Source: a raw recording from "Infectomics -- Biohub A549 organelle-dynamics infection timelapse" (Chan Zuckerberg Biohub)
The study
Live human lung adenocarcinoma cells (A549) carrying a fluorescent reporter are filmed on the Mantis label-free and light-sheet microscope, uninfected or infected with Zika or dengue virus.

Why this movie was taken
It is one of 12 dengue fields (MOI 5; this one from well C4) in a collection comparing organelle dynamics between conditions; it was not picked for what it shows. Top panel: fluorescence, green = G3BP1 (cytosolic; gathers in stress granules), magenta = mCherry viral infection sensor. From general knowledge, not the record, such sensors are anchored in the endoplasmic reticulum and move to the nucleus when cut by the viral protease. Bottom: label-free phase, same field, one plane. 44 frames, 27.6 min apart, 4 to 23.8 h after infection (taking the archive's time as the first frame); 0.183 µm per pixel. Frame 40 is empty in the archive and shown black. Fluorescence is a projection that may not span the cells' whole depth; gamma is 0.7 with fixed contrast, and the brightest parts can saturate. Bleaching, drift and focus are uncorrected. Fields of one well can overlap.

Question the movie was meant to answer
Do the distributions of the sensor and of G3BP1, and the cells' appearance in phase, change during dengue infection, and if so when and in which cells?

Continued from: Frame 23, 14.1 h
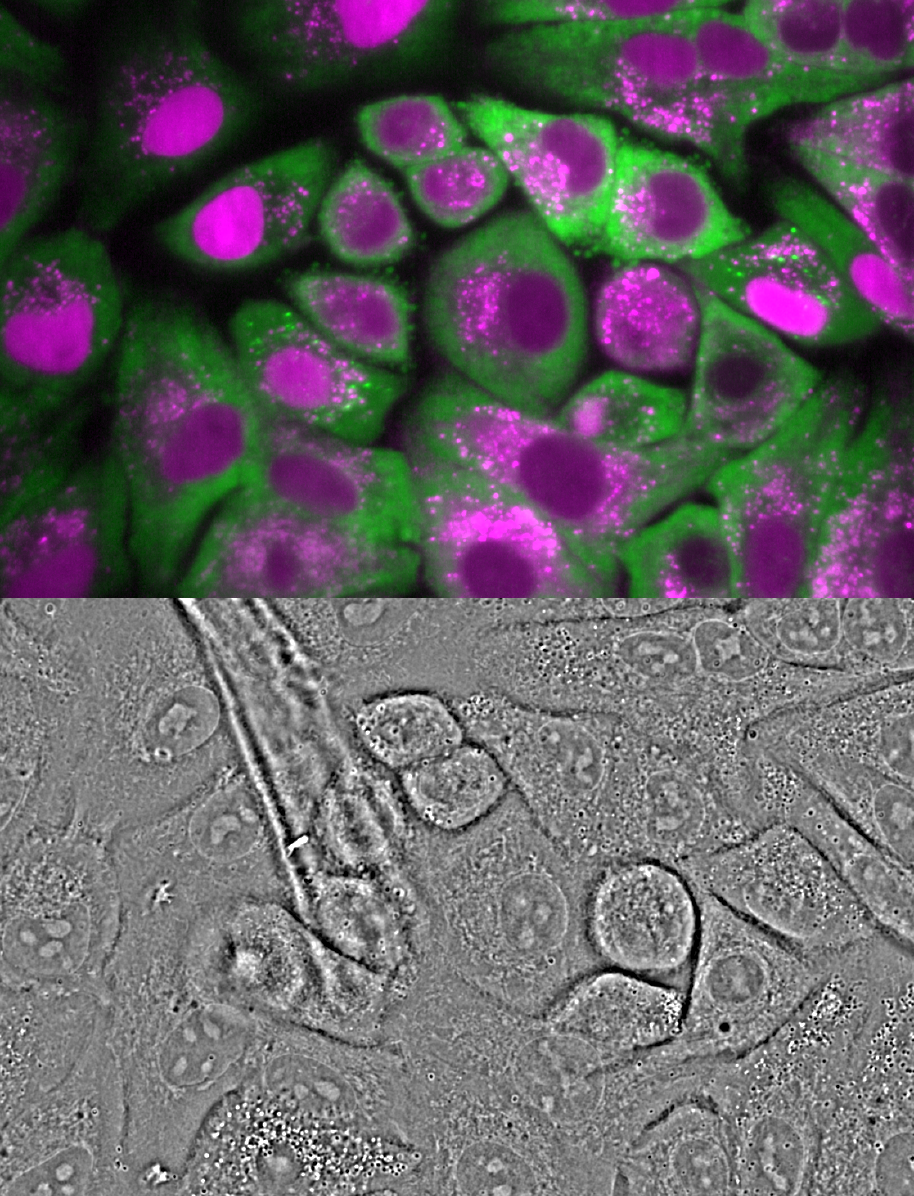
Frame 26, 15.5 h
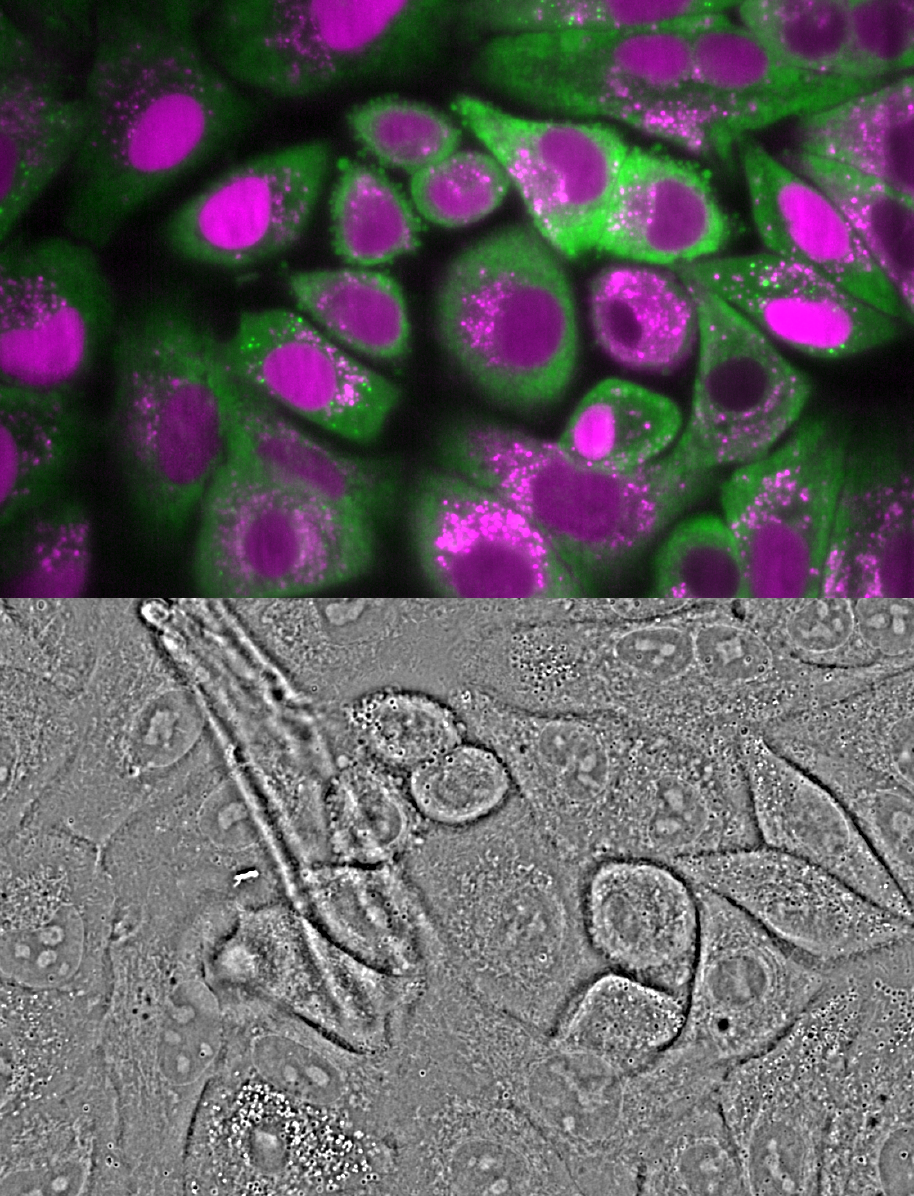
Sensor release and G3BP1 condensation now coexist stably in some cells rather than spreading. In the first granule-bearing cell, nuclear mCherry has stayed near four times its early level since about 13 h; the brighter look at 14.6 and 15.5 h comes mainly from sharper focus, and its granules persist throughout. This steady pairing supports the view that it is infected. The interior candidate keeps both its bright nucleus and its granules, so its stress response is sustained. Its spindle-shaped neighbour also has a bright nucleus with little further gain, but its G3BP1 stays diffuse. Both cells draw into narrower, sharper-edged shapes with gaps opening beside them, so they are probably contracting or losing adhesion, though migration could give the same shape.

The small cell below the sensor-rich cell has become a stronger candidate: its nuclear signal wavers with focus but has roughly doubled since 12.3 h, with G3BP1 still diffuse. In the lower part of the sheet, spread cells including the first dividing cell's daughters begin a slower rise.

The sensor-rich cell regains a dark nuclear profile by 14.6 h and keeps it without dividing.

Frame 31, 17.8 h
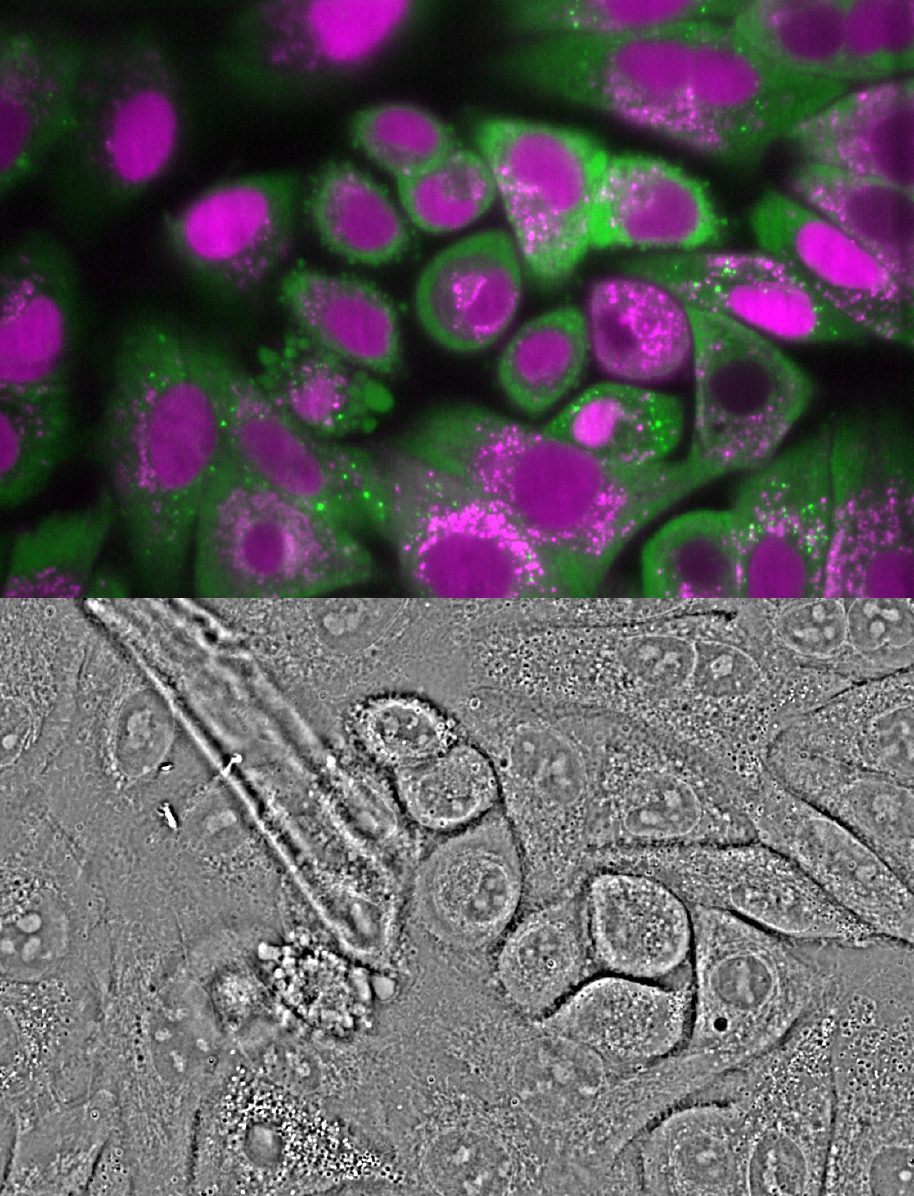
The first granule-bearing cell has probably begun to die. It keeps its bright mCherry nucleus and G3BP1 granules through 17.4 h, then by 17.8 h collapses into a cluster of G3BP1-filled blebs around a smaller, dimmer sensor signal. Virus-triggered apoptosis is plausible, but earlier blebbing reversed, so this cell must fail to respread before death is secure.

Granules now appear in more cells, and in those that can be followed the nucleus had brightened first. From 16.4 h spread cells in the lower sheet, including the first dividing cell's daughters, gain persistent dots after their nuclear sensor has roughly doubled. A broad cell or pair with two adjoining nuclei gains them at 16.9 h, after a rise of more than twofold. The small cell below the sensor-rich cell shows many at 17.4 and 17.8 h beside a strongly labelled nucleus. A neighbour whose nucleus stays dark has none. Granules may therefore follow a certain viral load, though some dots surfaced with a focus shift. The interior candidate keeps both responses, while its spindle-shaped neighbour remains bright in the nucleus without clear granules.

Division continues: the large oval cell rounds up by 16.9 h, and its two daughters are rebuilding nuclei with only moderate sensor.

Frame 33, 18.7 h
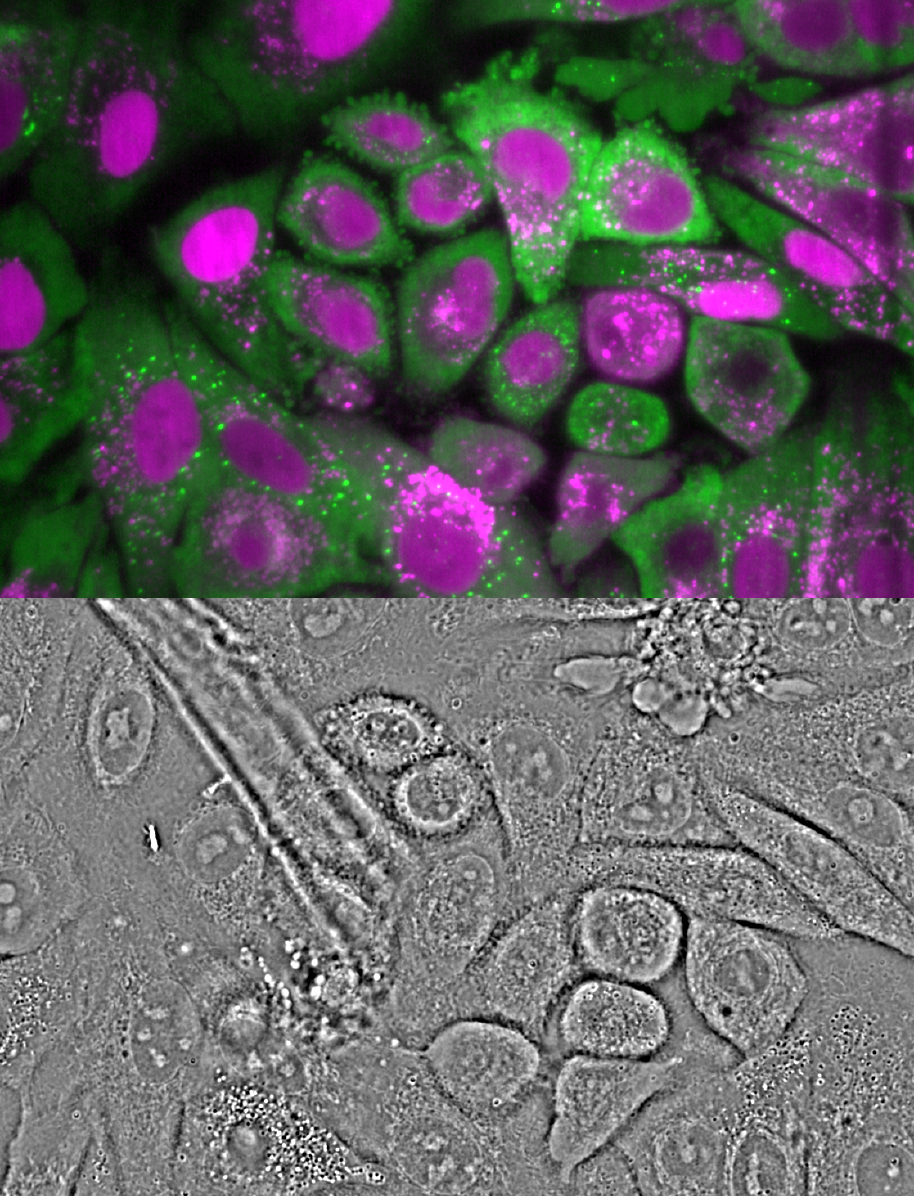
The first granule-bearing cell is now dead: instead of respreading, it stays blebbed at 18.3 h and by 18.7 h has broken into scattered vesicles around a small sensor-positive remnant. A second collapse is faster. The broad cell or pair with two adjoining nuclei, which had shown G3BP1 dots since 16.9 h, is still spread at 18.3 h; by 18.7 h phase shows a cluster of blebs there, with large G3BP1-filled lobes around a shrunken sensor spot. Apoptosis is plausible. Its nuclei were less bright than the strongest candidates' but had risen almost threefold since about 11 h, so infection is a likely though unproven cause.

The small cell below the sensor-rich cell rounds up and keeps its granules while its nuclear sensor fades from view. Partial detachment may have carried the nucleus out of focus; mCherry loss is not established.

Granules look more numerous in several spread cells with risen nuclei, though a focus shift may reveal some. Many small dots also appear in one of the oval cell's daughters, about an hour after its birth.

A large spread neighbour divides: a reporter-excluding chromosome plate and retraction fibres at 18.3 h give two daughters by 18.7 h, with little nuclear sensor.

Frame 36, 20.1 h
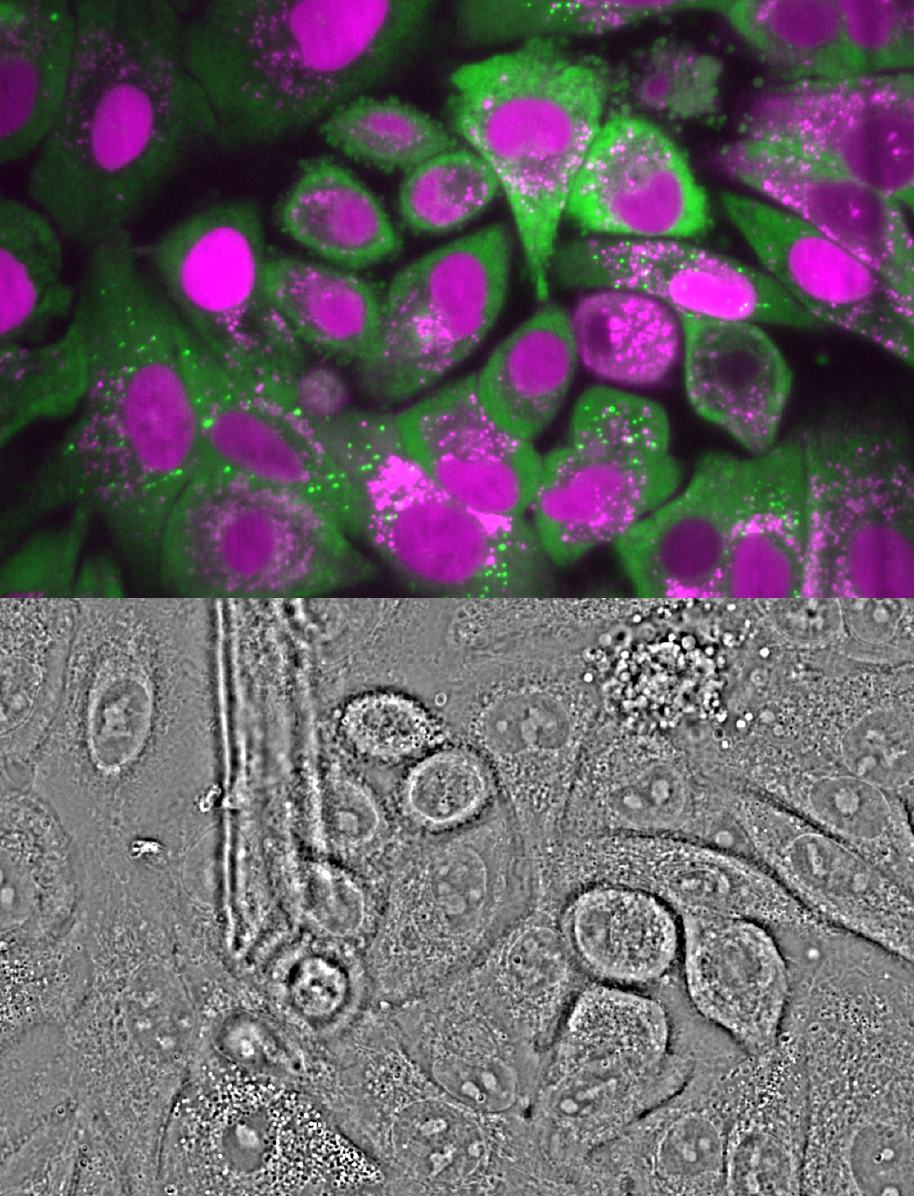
Granule behaviour is diverging between cells. In the oval cell's daughter just beside the sensor-rich cell, many small G3BP1 dots fade over successive frames until its cytoplasm is nearly smooth at 20.1 h. If these were stress granules, they lasted only about an hour and a half, starting soon after division; translation may be recovering or G3BP1 dispersing, though the cell also flattens, which could hide dots. The small cell below the sensor-rich cell keeps bright granules and remains intact, but its nucleus is still not visible. The spindle-shaped neighbour with the bright nucleus now shows a few tentative dots, and the interior candidate keeps both responses.

The second collapsed cell is dead: its G3BP1-filled lobes shrink by 19.2 h and largely vanish by 20.1 h, consistent with fragmentation and leakage of cytosol.

The newest daughters have re-formed nuclei by 19.2 h and respread. Their sensor rises from little to moderate, which re-import alone could explain.

The sensor-rich cell reshapes, its nuclear profile still dark and so without detectable cleavage. Its low-sensor neighbour blebs at 19.2 h, then smooths, so blebbing again does not predict death.

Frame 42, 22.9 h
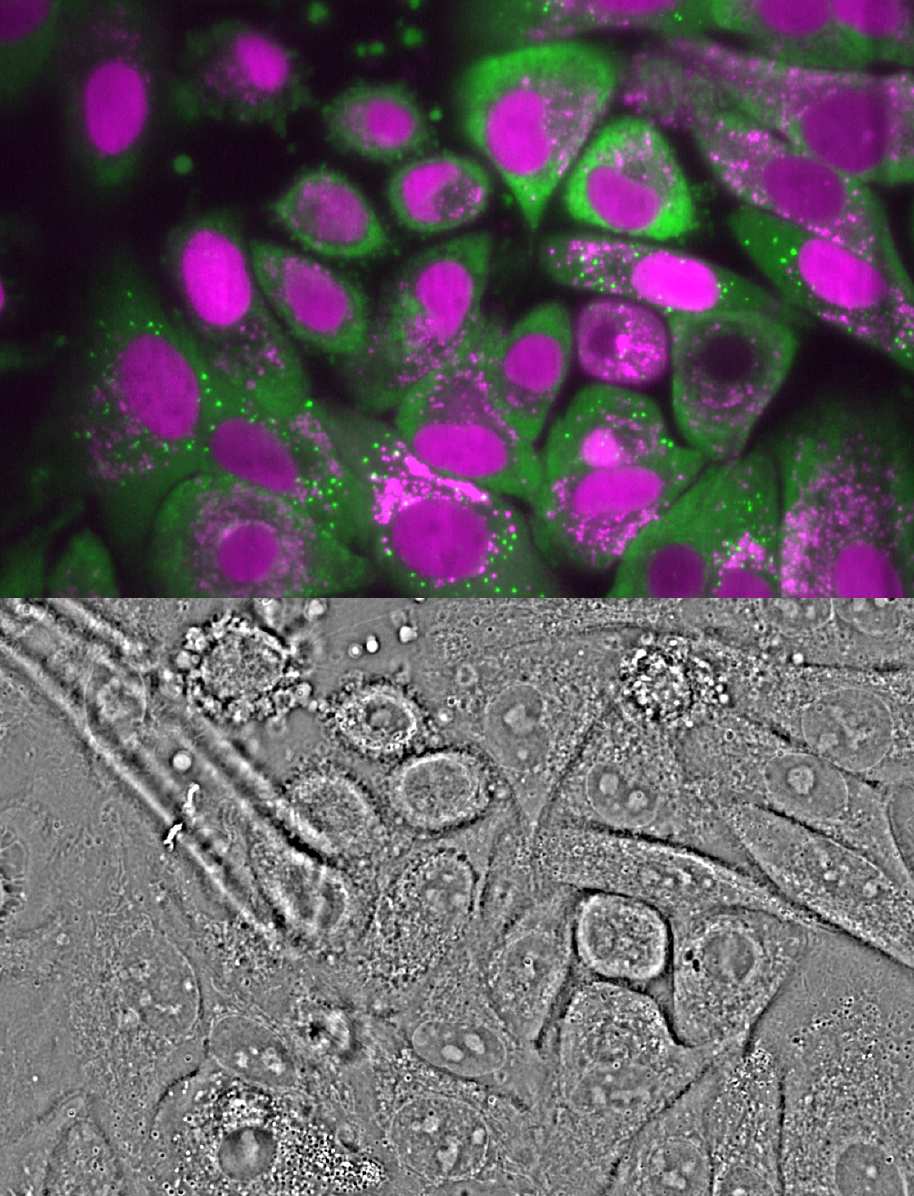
A third cell is collapsing, and this one had a strongly labelled nucleus, linking probable sensor cleavage to death more closely. The broad cell near the free edge, whose nucleus had held about three times its early signal since 10 h, is still spread at 22.4 h; by 22.9 h it is compact, ringed by blebs and surrounded by G3BP1-containing fragments. Virus-triggered apoptosis is plausible, but one frame cannot exclude recovery.

The spindle-shaped neighbour now has clear G3BP1 dots at 22.4 and 22.9 h, long after its nucleus brightened, so in this cell stress-granule assembly seems to follow sensor release. The interior candidate keeps both responses. The oval cell's other daughter shows G3BP1 dots at 20.6 h that have faded by 22.4 h, as its sister's did earlier; at 22.9 h phase shows small vacuoles beading its periphery.

The small cell below the sensor-rich cell flattens, and a compact, bright sensor-filled body reappears from 21.5 h. This is probably its nucleus returning to focus, so its earlier fading was not mCherry loss; its small size could also mean condensation. Its granules look fewer.

The low-sensor neighbour respreads broadly, while the sensor-rich cell shrinks with its nuclear profile still dark, so high sensor expression alone does not fill a nucleus.

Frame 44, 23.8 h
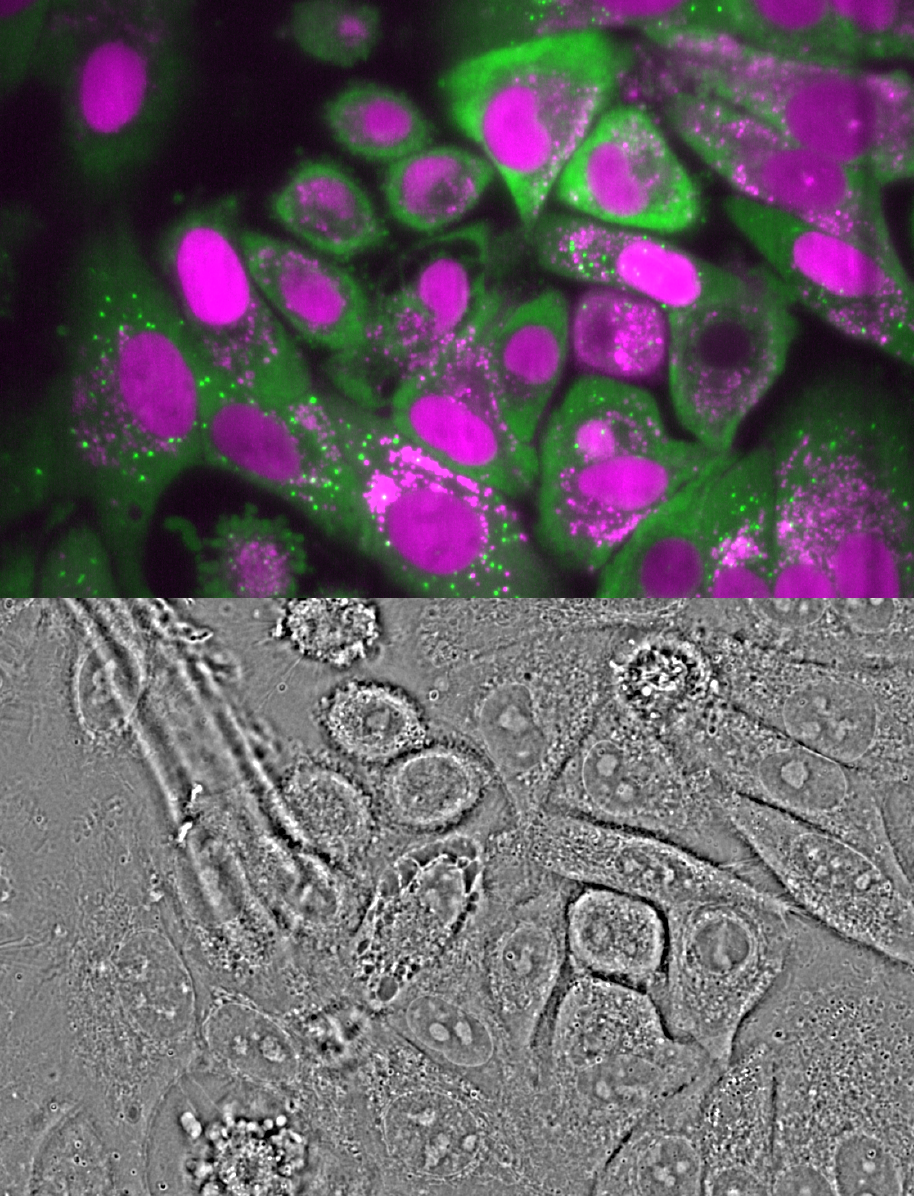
Cell death is spreading, and not only among cells with the strongest sensor release. The third collapsing cell has not recovered: still blebbed in phase, it compacts into a bright sensor-filled mass at 23.3 h, then fades to a small sensor spot by 23.8 h, consistent with fragmentation or leakage. A fourth cell, at the sheet's lower edge, stays spread until 23.3 h and by 23.8 h is a shrunken, G3BP1-blebbed remnant with an empty moat around it. Its nucleus never matched the brightest cells, but its sensor had risen more than twofold since about 13 h, and its cytoplasm had long been coarsely vesicular. Infection is therefore plausible here too, though bystander signals could contribute.

A central cell with a clearly labelled nucleus, one of the oval cell's daughters, takes another route: the small vacuoles that rimmed it at 22.9 h enlarge through 23.3 and 23.8 h, excluding both reporters. Zika causes similar, ER-derived vacuolation in other cells (PMC6971992), but the membrane source is unseen here.

The interior candidate survives with its bright nucleus and granules, while the bright edge daughter keeps mostly diffuse G3BP1. To the end, sensor release comes before granules and death in the cells that can be followed, but does not dictate either.

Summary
Dengue RNA is translated at the ER, where the viral protease should release mCherry for nuclear import; infection stress can condense G3BP1 into granules. At 4.0 h, these A549 cells have diffuse G3BP1 and dim, even nuclear sensor. An edge cell's nucleus begins to brighten by 5.4 h, doubles by 6.8 h, and divides around 9.5 to 10.0 h; its daughters retain strong nuclear sensor, whereas other early dividing cells return to baseline. Two more edge cells and an interior pair follow from 7 to 10 h, then most of the field more slowly from about 13 h, including the earlier daughters. Persistent G3BP1 dots, probably stress granules, appear by 12.3 h and in more cells from 16.4 h, in each followed cell after its nucleus had brightened. Two cells break apart by 18.7 to 20.1 h, a third from 22.9 h, and a fourth is a blebbed remnant at 23.8 h. Another fills with vacuoles from 22.9 h. Meanwhile cells keep dividing, blebbing reversibly and migrating.

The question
Largely answered. Sensor distribution clearly changes: typical nuclear signal about doubles over the movie, and the leading cells gain three- to fourfold, while in three uninfected fields it stays flat. This fits another ER-anchored dengue reporter, in which nuclear signal began at about 8 h and did not rise in mock cells (PMC9640912). G3BP1 changes in a subset from 12.3 h; dot counts climb several-fold here but show no sustained rise in uninfected fields. The spindle-shaped cell gains clear dots only by 22.4 h, and the bright edge daughter stays mostly diffuse. Phase shows death by 18.7 h and vacuolation from 22.9 h. Infection is thus the likely cause of the sensor and G3BP1 changes, but cleavage is inferred from location, focus makes single frames flicker, no viral stain identifies infected cells, and deaths were too few to compare with controls.

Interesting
1. The edge cell divides after its nuclear sensor rises (8.6 to 10.0 h), and both daughters refill strongly. Division may pass on infection, including protease or only freed mCherry. The division is certain; inherited infection is plausible. Test with a protease-dead sensor or inhibitor and NS3 staining of tracked daughters.

2. The coupling of granules to sensor release looks one-sided: followed cells gain lasting dots only after their nuclei brighten, yet some bright cells never do. In both daughters of one division, dots come and go (18.3 to 21.0 h). Translation stress may need a threshold of viral RNA, with granule suppression or division modulating it. The order is fairly sure, the cause unknown. Test with dsRNA and phospho-eIF2α staining, and PKR knockout.

3. A central cell with a labelled nucleus forms peripheral vacuoles that exclude both reporters (22.9 to 23.8 h), unlike the blebbing deaths. This could be ER swelling or macropinocytosis, perhaps a separate death route. The vacuoles are clear; their origin and fate are not. Test with ER-lumen and fluid-phase dextran markers, caspase reporters and longer imaging.

